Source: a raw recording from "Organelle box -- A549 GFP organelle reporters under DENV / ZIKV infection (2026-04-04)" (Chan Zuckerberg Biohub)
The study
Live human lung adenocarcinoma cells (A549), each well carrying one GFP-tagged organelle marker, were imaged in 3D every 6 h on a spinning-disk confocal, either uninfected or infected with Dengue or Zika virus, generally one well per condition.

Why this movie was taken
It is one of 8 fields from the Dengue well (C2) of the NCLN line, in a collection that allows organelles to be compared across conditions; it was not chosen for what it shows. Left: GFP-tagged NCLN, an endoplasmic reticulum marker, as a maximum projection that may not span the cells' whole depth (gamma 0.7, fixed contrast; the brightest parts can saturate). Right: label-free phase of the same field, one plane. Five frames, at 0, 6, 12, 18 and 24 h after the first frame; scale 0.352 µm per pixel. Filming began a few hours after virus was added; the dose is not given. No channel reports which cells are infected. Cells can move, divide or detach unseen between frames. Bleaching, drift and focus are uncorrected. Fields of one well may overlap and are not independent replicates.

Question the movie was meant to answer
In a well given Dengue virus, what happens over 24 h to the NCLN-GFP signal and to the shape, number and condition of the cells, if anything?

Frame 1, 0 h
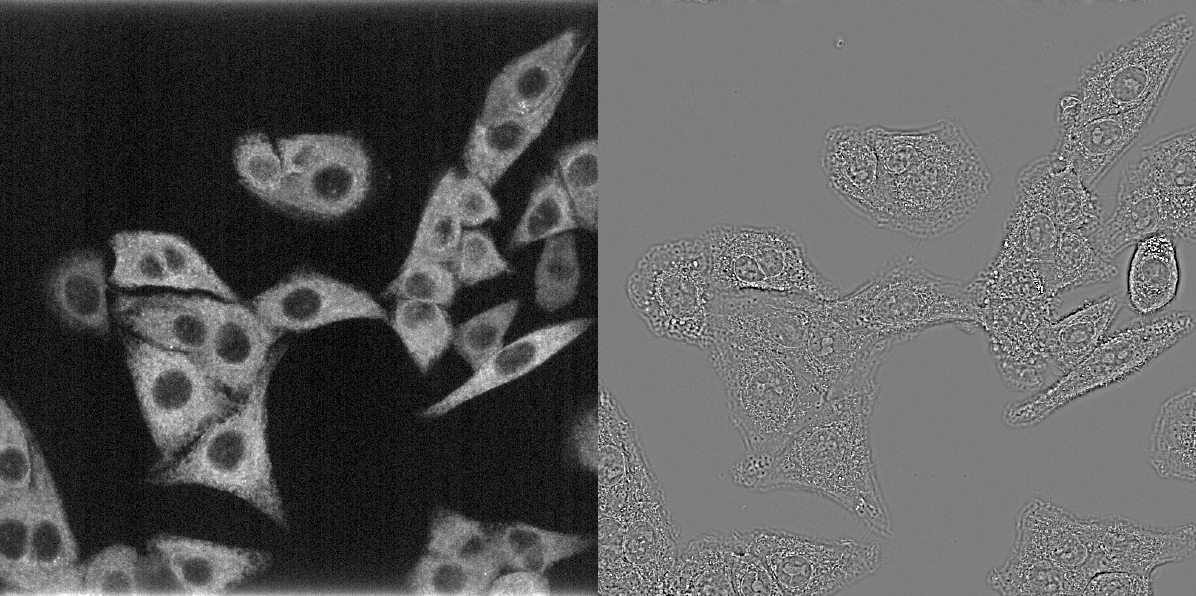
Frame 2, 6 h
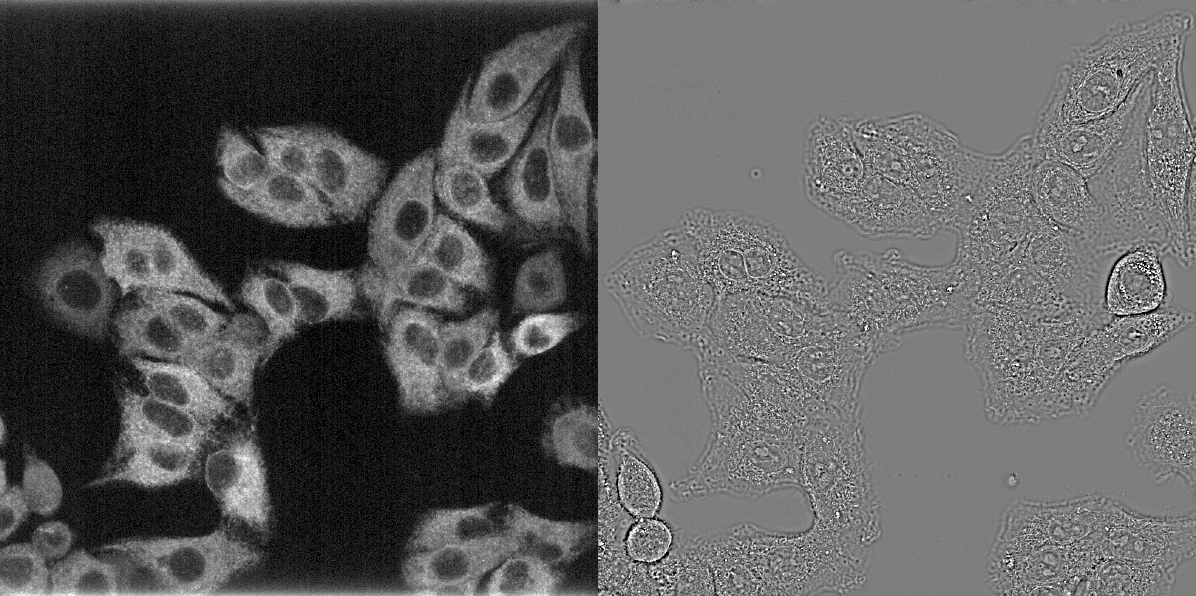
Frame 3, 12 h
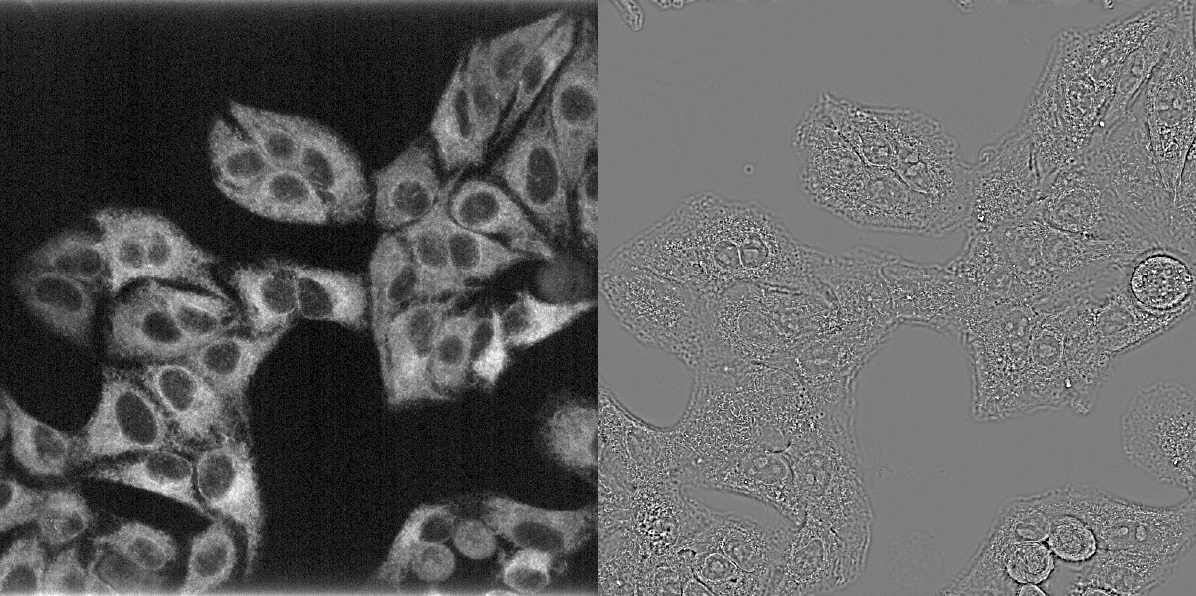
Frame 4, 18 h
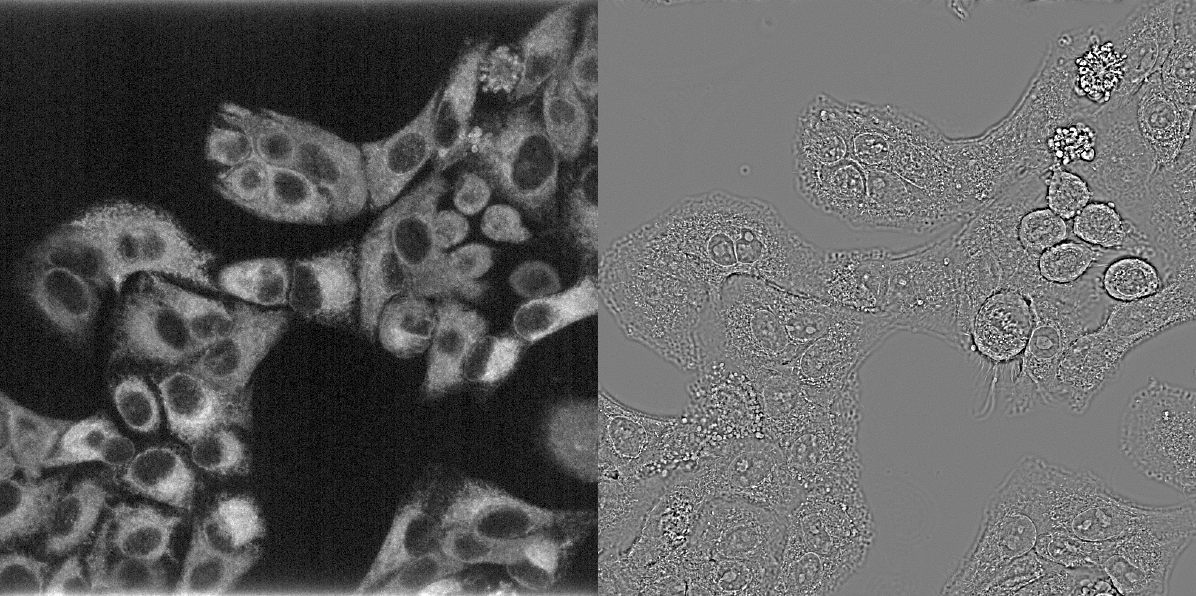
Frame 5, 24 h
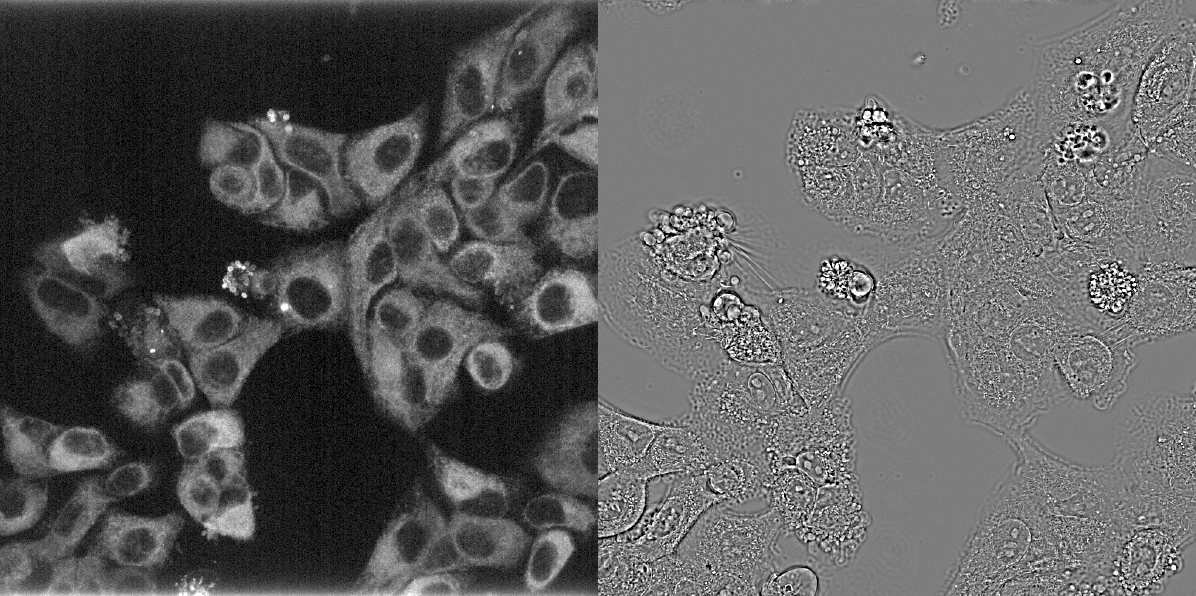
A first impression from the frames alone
Probable sisters share mirrored ER, but one shrinks first and dies while the other re-extends its ER. Seen: one large nucleus at 0 h is replaced by two by 6 h. At 12 h the two nuclei are similar in size and abut, with NCLN mostly on the far sides. At 18 h the mirror arrangement persists, but the left cell is smaller, smoother-edged and brighter, and its nucleus is smaller and hazier than its partner's. At 24 h a cluster of NCLN-bright rings lies near the left cell's position, and the right cell has a large nucleus with ER nearly all round it. Inference: one-sided ER is reversible and did not decide fate. Loss of cell and nuclear size may have marked commitment to death within the 6 h before blebbing. Unequal viral load between sisters could cause the split, but so could ordinary sister-to-sister variation in apoptosis timing. Sisterhood and identity across the gaps are not proven.

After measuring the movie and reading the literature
One likely sister cell dies, the other spreads
In one pair of neighbouring cells in a dish given Dengue virus, probably born from one division, one cell broke up while the other was still flat and spread 24 h into filming; why they differed cannot be told from this movie.

The tests that would settle why these cells differed cannot be run here: there is no infection reporter, death reporter, z-stack or frame interval shorter than 6 h. What remains is 1 probable sister pair in 1 movie, with no clear repeat in 5 other movies, where pairs were not tracked exhaustively.

Seen: one cell at 0 h is replaced by two abutting cells at 6 h, with ER mostly on their outer sides at 12 and 18 h. By 24 h the left position holds blebs and a round body; the right cell is flat, with ER all round its nucleus. Sisterhood and the source of the blebs are inferred.

Several details of the first reading weaken. The left nucleus measures smaller at 18 h by two methods, but they disagree on the amount (120 to 80, or 123 to 43 µm2), and ER signal veils part of it in the maximum projection. Projection could therefore produce some of the apparent shrinkage and haze. Haze was already present at 6 h. The left cell is not clearly brighter, and its shrinkage depends on threshold. Growth of the right nucleus appears by one method (95 to 169) but not the other (158 to 161), and its ER total at 24 h depends on where its right border is drawn (757-1081 against 943 at 18 h). So re-extension of ER cannot be separated from spreading.

Mirrored ER is plausibly geometric, since phase shows the shared border beside both nuclei, and strong one-sidedness occurs uninfected: 8 of 59 nuclei at 18 h against 5 of 46 in Dengue. Against this, at 24 h it is 1 of 62 uninfected and 9 of 38 in Dengue; density differs and there is one well each, so an infection effect is neither shown nor excluded.

In Dengue field 7, one cell with a smaller, hazier nucleus than its partner at 18 h is intact at 24 h. It shows that small and hazy is not enough to foretell death within 6 h, but its nucleus did not shrink, so shrinkage itself is untested. Blebbing bodies at 24 h number about 7-11 per Dengue field and 1-2 per uninfected field by eye, so catching one member of a pair dead is unsurprising.

No source paper exists. The nearest known result opened is that sister death times are correlated but imperfectly so under vincristine (PMC6303304). Only the setting is new: one pair in a Dengue-exposed well. I judge it real but ordinary unequal death timing, cause unknown.

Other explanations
1. L's nuclear shrinkage at 18 h is an early step of death: about 40%, compatible with the above. For: two methods show a fall. Against: veiled nucleus, one cell. A Dengue field 7 cell with a smaller, hazier nucleus than its partner at 18 h (ratio 0.75 v 0.47) is intact at 24 h. That cell speaks against small-and-hazy as sufficient; its nucleus did not shrink (radial 32, 40, 33; threshold 14, 15, 24 µm2), so it does not test shrinkage.
2. Height, tilt or overlying ER in the maximum projection makes L's nucleus look small and hazy: about 50% as a contributor. Needs the stack.
3. Dengue-driven ER clustering, dispersing in the survivor: about 10%. For: 24 h asymmetry excess in Dengue (9 of 38 v 1 of 62) and PMC10754076. Against: uninfected caps; that paper describes clustering as tending to be irreversible.
4. Unequal viral load: untestable, about 15%.
5. Not sisters, or an exchange of cells in a 6 h gap: about 15%.

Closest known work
Nearest: PMC6303304 (passages opened). Sister death times correlated but imperfectly (r=0.54) under vincristine in leukemia cells. Same: sisters need not die together. Differs: drug, cell type. Left as new: only that one probable pair in a Dengue-exposed A549 well was seen split at one time point.
PMC4461398 (passage opened): under TRAIL, death times are highly correlated in newborn sisters and decorrelate in 1-2 divisions; differs: death ligand.
PMC10754076 (passages opened): flavivirus, mainly Zika in the passages read, concentrates ER beside the nucleus; differs: viral markers, no sister fate.
PMC9640912 (passages opened): live ER and Dengue protease reporter in U2OS; no sister result in passages returned.
PMC4697809 (passages opened): heterogeneous single-cell interferon response in Dengue-infected A549; no sister result in passages returned.
PMC9359995 (abstract passage only): chromatin compaction before nuclear shrinkage in neurons.
PMC2045667 (search opening only): Dengue triggers ER stress response in A549.

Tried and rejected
Automatic phase-variance corpse count failed: uninfected fields scored as high as Dengue fields; replaced by a by-eye count. Phase cross-correlation was uninformative and GFP correlation may have locked on camera pattern, so drift is not excluded. A rectangular crop wrongly made R smaller than L at 18 h; replaced by outlined masks. My first claims that R's ER total barely changes and its nucleus grows did not survive the border and threshold tests. Automatic detection missed L's nucleus at 18 h. Fates of other one-sided cells could not be tracked reliably. A search for Dengue and daughter-cell fate found no match.

